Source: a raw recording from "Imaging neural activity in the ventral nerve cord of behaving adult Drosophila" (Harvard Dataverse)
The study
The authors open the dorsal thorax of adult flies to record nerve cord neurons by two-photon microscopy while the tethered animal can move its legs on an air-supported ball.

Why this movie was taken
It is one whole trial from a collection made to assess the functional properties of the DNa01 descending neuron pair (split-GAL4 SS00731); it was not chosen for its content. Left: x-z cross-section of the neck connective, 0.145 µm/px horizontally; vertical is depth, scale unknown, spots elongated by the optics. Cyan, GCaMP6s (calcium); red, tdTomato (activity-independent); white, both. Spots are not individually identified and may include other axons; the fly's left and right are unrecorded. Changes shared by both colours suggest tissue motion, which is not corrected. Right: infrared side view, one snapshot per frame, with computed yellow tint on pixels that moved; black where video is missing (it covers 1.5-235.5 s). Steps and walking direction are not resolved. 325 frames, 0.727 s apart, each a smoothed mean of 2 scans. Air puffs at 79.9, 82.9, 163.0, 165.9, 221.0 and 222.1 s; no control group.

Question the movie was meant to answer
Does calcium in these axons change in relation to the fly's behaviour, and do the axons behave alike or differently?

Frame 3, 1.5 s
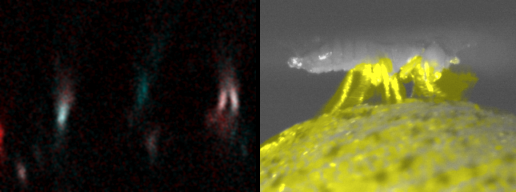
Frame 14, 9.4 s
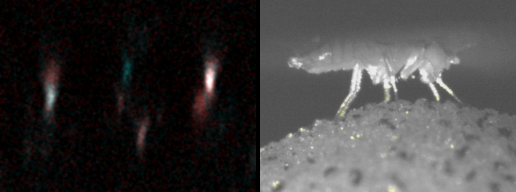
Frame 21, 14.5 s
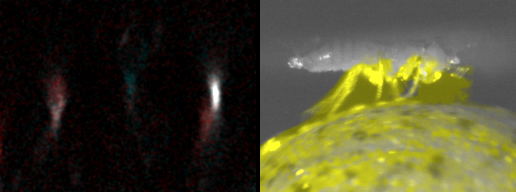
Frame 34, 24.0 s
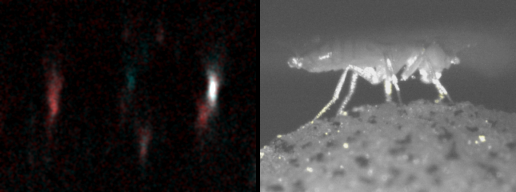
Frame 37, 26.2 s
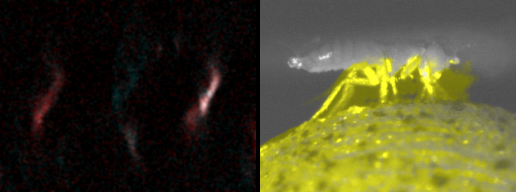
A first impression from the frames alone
The two axons share a walking/rest signal but trade off during walking. Seen: GCaMP6s drains from both axons in long rests (142.5-150.5 s and 161-165 s). During sustained walking the brightest axon usually dips when the partner rises (near 42, 92, 120, 126, 212 and 230 s), although both can be high together (172-174 s). Measured in the notes: r = -0.64 more than 5 s into walking, and -0.52 after allowing for position, tdTomato level and drift. The two other flies showed the shared rest/walk signal but no anticorrelation. Inference: a common locomotor gain and an opposed bias, such as steering, may add in the same axons. This fly's strong push-pull may reflect unusual turning, or an artefact peculiar to this preparation.

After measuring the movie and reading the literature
Paired steering axons: shared walking drive, opposite bias
In one recording of a walking fly, two axon groups in the neck both lost calcium when the fly stopped, yet in all seven longer walks one tended to rise as the other fell, which fits a left-right pair already known to signal turns, although turning could not be measured here.

What cannot be tested comes first: this video does not give the fly's turning or forward speed, and the spots are not individually identified. A blur measure on the ball saw walking but had no relation to the left-right difference; it was never validated for turning.

DNa01 neurons are a left-right pair running from brain to nerve cord. In this trial the two lateral axon groups share one signal: at rest, calcium falls to 0.56 (left spot) and 0.32 (right) of its walking level. During established walking they oppose each other, r = -0.59, in 7 of 7 bouts, beyond every circular shift tested. At 8 of 9 left peaks the right spot is below its walking median. The right-hand dips are modest: right green drops 12% while left green doubles.

The usual artefacts do not produce this. The red signals rise and fall together (0.82), so motion pushes towards a positive correlation. Position and red controls leave -0.58; clip-free frames give -0.68. Skipping frames, differencing, dropping the background step, pooling the red denominator and excluding times after puffs all leave about -0.6. Two measures are weaker: green alone (-0.17), where shared motion remains, and display values without undoing gamma (-0.20).

The opposition does not repeat in raw form: 0 of 3 other movies, and 8 of 16 of their bouts, are negative. Removing a filtered walking signal exposes -0.42 in fly 3 and in one fly 1 trial, and -0.13 in the other. Independent synthetic signals did not yield such values, but a simpler walking model leaves only one trial clearly negative. Control spots reached -0.23. So the opposition is firm in one trial of one fly and suggestive in two others. This fly rarely stops, which may let it show; that is an inference.

A common walking drive plus an opposed steering-like bias is the best explanation, but it rests on other studies. The source paper links both cells to forward walking and side-only events to same-side turns. Calcium imaging of the same pair relates its difference to rotational velocity in ten flies and analyses the sum against walking. Electrophysiology shows DNa01 depolarised before ipsilateral steering and hyperpolarised at stops; explicit anticorrelation and a see-saw circuit are described for DNa02.

The observation is real in this trial; its meaning is known in kind and untested here. Only its size in this one fly is unreported in what I read.

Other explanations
1. Tissue motion or rolling, about 4%. Against: red in the two spots is positively correlated (0.82); position and red controls leave -0.58. Depth motion is not fully corrected.
2. Projection, averaging or display, about 3%. Two-scan averaging and smoothing: every-third-frame and 3-frame-difference values are unchanged. Contrast is fixed per channel, so it cannot couple the spots. Clipping: -0.68 in clip-free frames, though it compresses the right axon. Gamma matters for size (-0.20 if not undone).
3. Mixed spots, about 7%. The x-z section is a single plane and each lateral group contains a redder neighbour, so one signal may not be DNa01. Brightest-pixel measure: -0.54. Neighbour controls gave up to -0.23 (fly 3 second left spot against right) and -0.13 (medial spot against right here).
4. Opposed bias unrelated to turning (posture, side-specific input), about 6%. Cannot be excluded without yaw; puffs do not cause it.

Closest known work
Nearest: PMC12778575, Cell (opened, passages). Calcium imaging of the DNa01 pair with the same driver halves; during walking the right-left difference tracks rotational velocity (10 flies), and the sum is analysed against forward velocity and walking versus not walking. I did not see DNa01's own sum statistics. Differs: jGCaMP7s, yaw measured.
PMC6197219 (opened, passages): same dataset; walking link and side-specific turning. Differs: no anticorrelation within walking in what I read.
PMC12279373, eLife 2025 (opened, passages): DNa01 depolarised before ipsilateral steering, hyperpolarised at stops; two example dual DNa01 recordings relate yaw to the difference. 'Anti-correlated when turning' and the see-saw circuit are stated for DNa02, not DNa01.
PMC9605690, eLife 2022 (opened, passages): many walking descending neurons encode turning; cites DNa01.
Left as new: only the size and lopsidedness of the opposition in this one trial.

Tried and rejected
Signed yaw from ball blur: sees walking, no relation to the difference in this fly and none consistent elsewhere; unvalidated.
'The opposition is general across flies': not kept; 0 of 3 other movies show it raw, and the residual form depends on the walking model.
'It is absent in the other flies': not kept either, for the same residual results.
Motion, clipping, smoothing, background and puffs as the cause: not supported.
A lag between the axons: strongest at zero lag, -0.36 after high-pass filtering.

